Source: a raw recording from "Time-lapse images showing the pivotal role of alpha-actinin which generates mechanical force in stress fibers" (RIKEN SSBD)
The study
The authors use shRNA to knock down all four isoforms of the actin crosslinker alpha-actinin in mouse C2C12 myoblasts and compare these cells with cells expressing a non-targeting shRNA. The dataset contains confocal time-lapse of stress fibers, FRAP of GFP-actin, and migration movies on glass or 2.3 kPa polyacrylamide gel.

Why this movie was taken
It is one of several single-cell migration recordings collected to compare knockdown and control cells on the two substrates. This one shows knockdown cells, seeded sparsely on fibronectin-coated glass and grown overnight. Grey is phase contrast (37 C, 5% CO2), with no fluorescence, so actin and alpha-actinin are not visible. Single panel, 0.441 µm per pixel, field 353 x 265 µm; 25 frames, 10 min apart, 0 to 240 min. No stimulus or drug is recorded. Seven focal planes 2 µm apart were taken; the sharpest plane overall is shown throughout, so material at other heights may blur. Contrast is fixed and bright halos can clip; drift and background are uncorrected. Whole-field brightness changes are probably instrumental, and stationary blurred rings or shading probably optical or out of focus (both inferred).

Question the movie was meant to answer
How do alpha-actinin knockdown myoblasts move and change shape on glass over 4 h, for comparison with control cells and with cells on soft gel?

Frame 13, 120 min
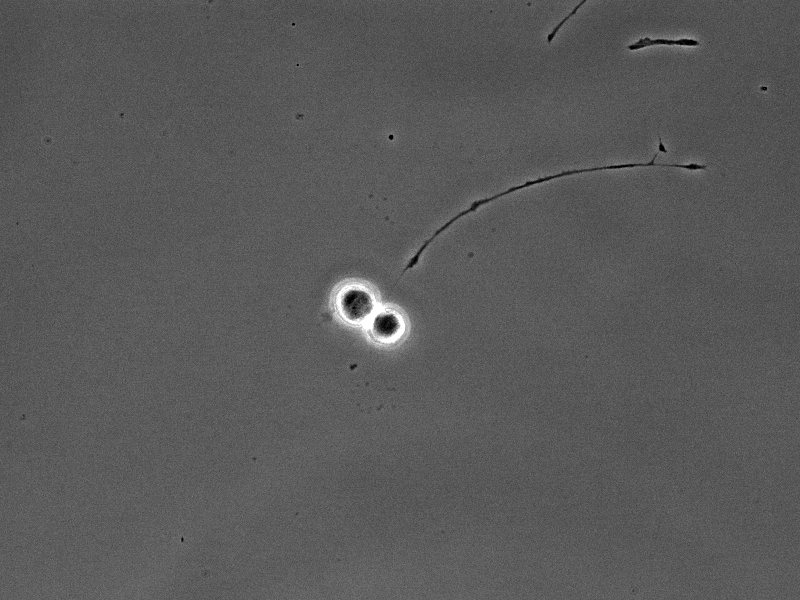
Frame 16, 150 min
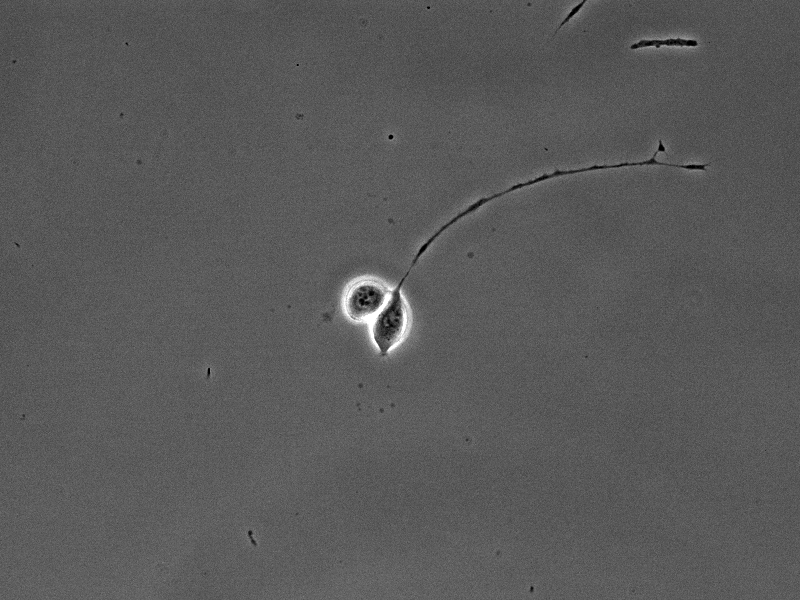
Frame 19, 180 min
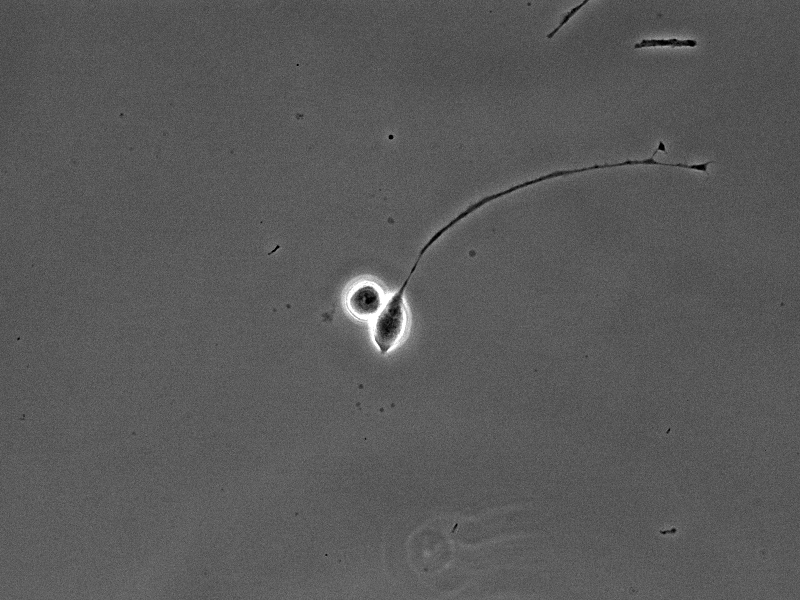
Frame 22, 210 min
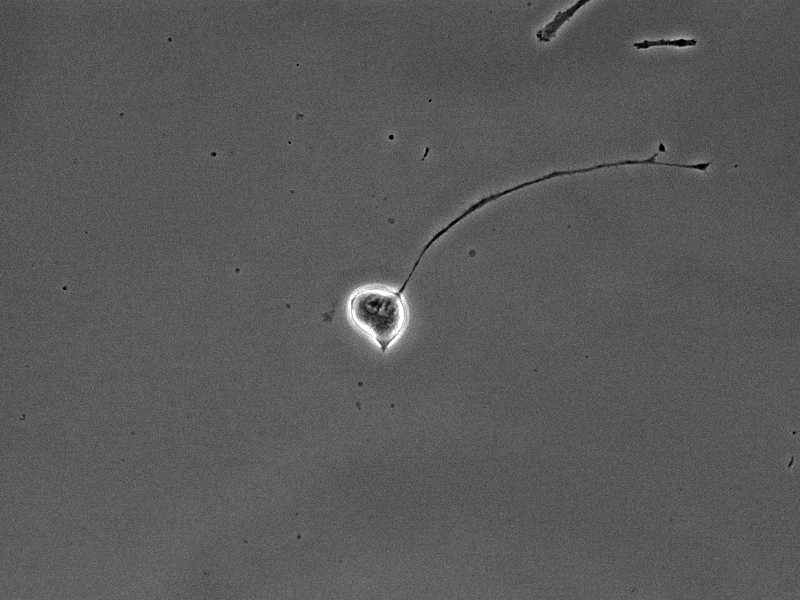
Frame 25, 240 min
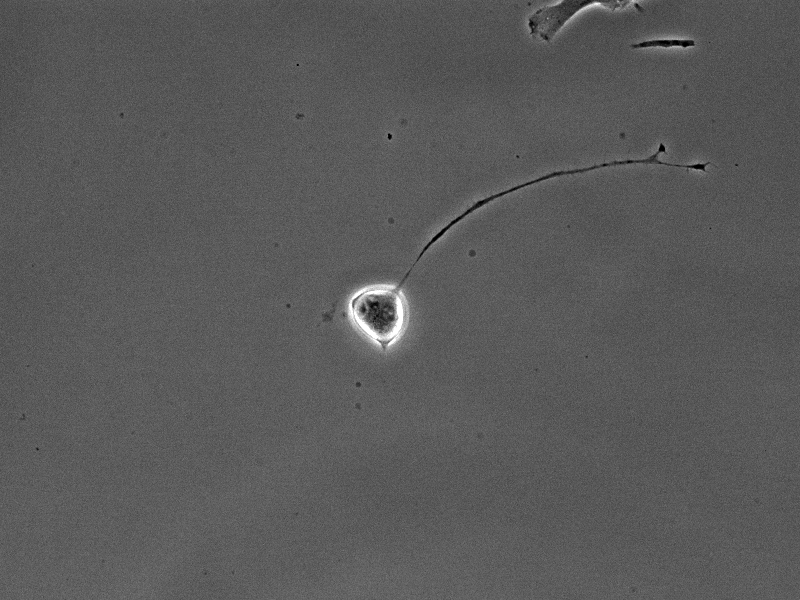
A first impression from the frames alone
Two deeply furrowed halves become one body 80-90 min after furrowing, starting at the tail side of the cleft. Seen: two halves are distinct from 120 to 190 min. At 200 min the cleft is filled on the tail side but still notched on the other side. At 210 min one halo surrounds one teardrop body, and no cleft reopens by 240 min. Inference: an uncut intercellular bridge widened and the furrow regressed, probably leaving a binucleate cell. The regression is late and begins on one side, next to the tail neck. This suggests the tail-linked half had cortex or membrane free to flow there, instead of a symmetric loss of the ring. Possible causes are weakened alpha-actinin crosslinking, poor adhesion, trapped chromatin or phototoxicity. Overlap, or one half being engulfed by the other, would look similar. Another knockdown cell reportedly divided normally, so this is not a uniform knockdown effect.

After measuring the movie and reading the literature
Two nearly separate daughter cells merge back
In one muscle precursor cell treated to reduce an actin-linking protein, the two rounded halves of a dividing cell stayed apart for over an hour and then became a single body again, probably because the last step of division failed.

What cannot be settled comes first. This is one cell. No membrane, midbody or DNA label, no second focal plane and only 30 min after merging are available, and no control division was found in the movies opened. The cause is untested.

What is seen is clear. A dividing cell normally pinches into two halves joined by a thin bridge, and the daughters then flatten and pull apart. In this alpha-actinin knockdown myoblast the last step reversed. The cell was rounded at 110 min and formed two bodies at 120 min, with a bright cleft between them until 190 min. At 200 min the cleft had filled next to the long tail while the other side was still notched; at 210 min there was one convex body, which persisted to 240 min.

The grey level separating the halves in the central corridor is 241-255 while they are apart, 115-131 at 200 min and 50-66 afterwards. Wider searches give lower early values, 175-252, so a narrow link may have been present throughout. Profiles confirm a tail-side start. Drift and repeated frames are excluded. The merged area, 837 px, is near the 842 px expected from two coalescing spheres, but it depends on threshold and shape and falls further to 727 px.

Late furrow regression before abscission is the likeliest reading, about 75%. Overlap or close pressing of two cells is the main rival. A knockdown division that succeeded, in movie 0203_14, also lost its halo at one frame before the daughters parted, though it kept a waist. Two nuclei are not resolved in the merged body.

The two divisions differ in spreading. The successful pair grew from 19,922 to 34,547 px in 50 min; this pair stayed rounded at 7,964-8,795 px from 150 to 240 min. In fibroblasts, adhesion and traction help finish abscission, and stalled pairs occasionally regress to binucleate cells. The authors' review reports traction 30-60% lower after alpha-actinin depletion. A chain from knockdown to weak respreading to regression is possible, but the count is 1 of 2 readable knockdown divisions, with a third caught only at its furrow. Illness, phototoxicity or trapped chromatin would do as well, and an off-centre bridge would explain the one-sided start.

The record does not mention division, and the source paper could not be read. Furrow regression is well known. What remains is one real instance in a knockdown C2C12 cell, useful as a reason to count division outcomes in these cells.

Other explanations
1. Daughters separated or thinly bridged and merely overlapping, pressed together or one engulfed: about 18%. For: phase contrast in one plane cannot show a thin membrane; the successful division also lost its halo at one frame (125) before the daughters parted. Against: there a visible waist persisted, here the outline becomes convex and the level falls to 50-66. Deciding test (other planes, membrane label, longer follow-up) not available.
2. True fusion of two separated sister myoblasts: about 4%. For: C2C12 cells can fuse (established knowledge). Against: sparse undifferentiated cells 70-90 min after mitosis.
3. Sick cell, phototoxicity or failed adhesion as upstream cause, compatible with regression: about 30-35% as a contributor. For: the cell stays round to the end; a rounded control cell in NT 0203_11 lost its halo late and looked to be dying. Against: no obvious blebbing and no loss of halo by 240 min.
4. Chromatin trapped in the bridge: about 15% as a cause; neither visible nor excluded.
5. Focus, drift, frame or selection-of-plane artefact making the whole event: under 2%.
6. The first reader's idea that the tail-linked half had cortex or membrane free to flow: the tail-side start is seen once, the mechanism is untested. An off-centre bridge widening where it lay explains it equally well.

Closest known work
Nearest, PMC6702736 (passages opened): fibroblasts without adhesion stall before abscission with a septin-stabilised bridge; on re-adhesion most split and some become binucleate by furrow regression. Same: late regression tied to poor adhesion. Differs: human fibroblasts, forced suspension, regression rare and after many hours, no actinin knockdown. What is left as new: one instance in an attached alpha-actinin knockdown C2C12 cell, with a tail-side start.
PMC5823655 (passages opened): tension on fibronectin breaks the bridge, fewer divide on soft matrix, regression uncommon. Same: separation can depend on traction. Differs: as above.
PMC5412395 (passages opened): time-lapse of v-Src cells shows furrow regression giving binucleate cells. Same: outcome. Differs: oncogene-induced.
PMC11347286 (passages opened): alpha-actinin depletion lowers traction stress by 30-60%. Same: cells and knockdown. Differs: passages read concern interphase.
PMC11433389 (abstract; word search no match): alpha-actinin Ain1p in fission yeast cytokinesis. Same: protein family. Differs: walled yeast.
A 2007 mammalian study of alpha-actinin in cytokinesis (Mukhina and colleagues) is recalled from memory; the search did not return it, so it is a lead only.

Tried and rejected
Halo loss alone as proof of merging: rejected, the successful division in 0203_14 also drops to 125.
Halo-limited segmentation found only one of the two bodies in frames 15-18, so area sums use frames 13, 14, 19 and 20; at frame 21 its two bodies are already joined by grey material.
Texture-area mask includes tail, halo and processes; used only for within-movie trends.
Counting nuclei in the merged body: texture at 210-240 min does not resolve two.
Absence in controls: no division seen, not testable.
Other focal planes: not in the movie.

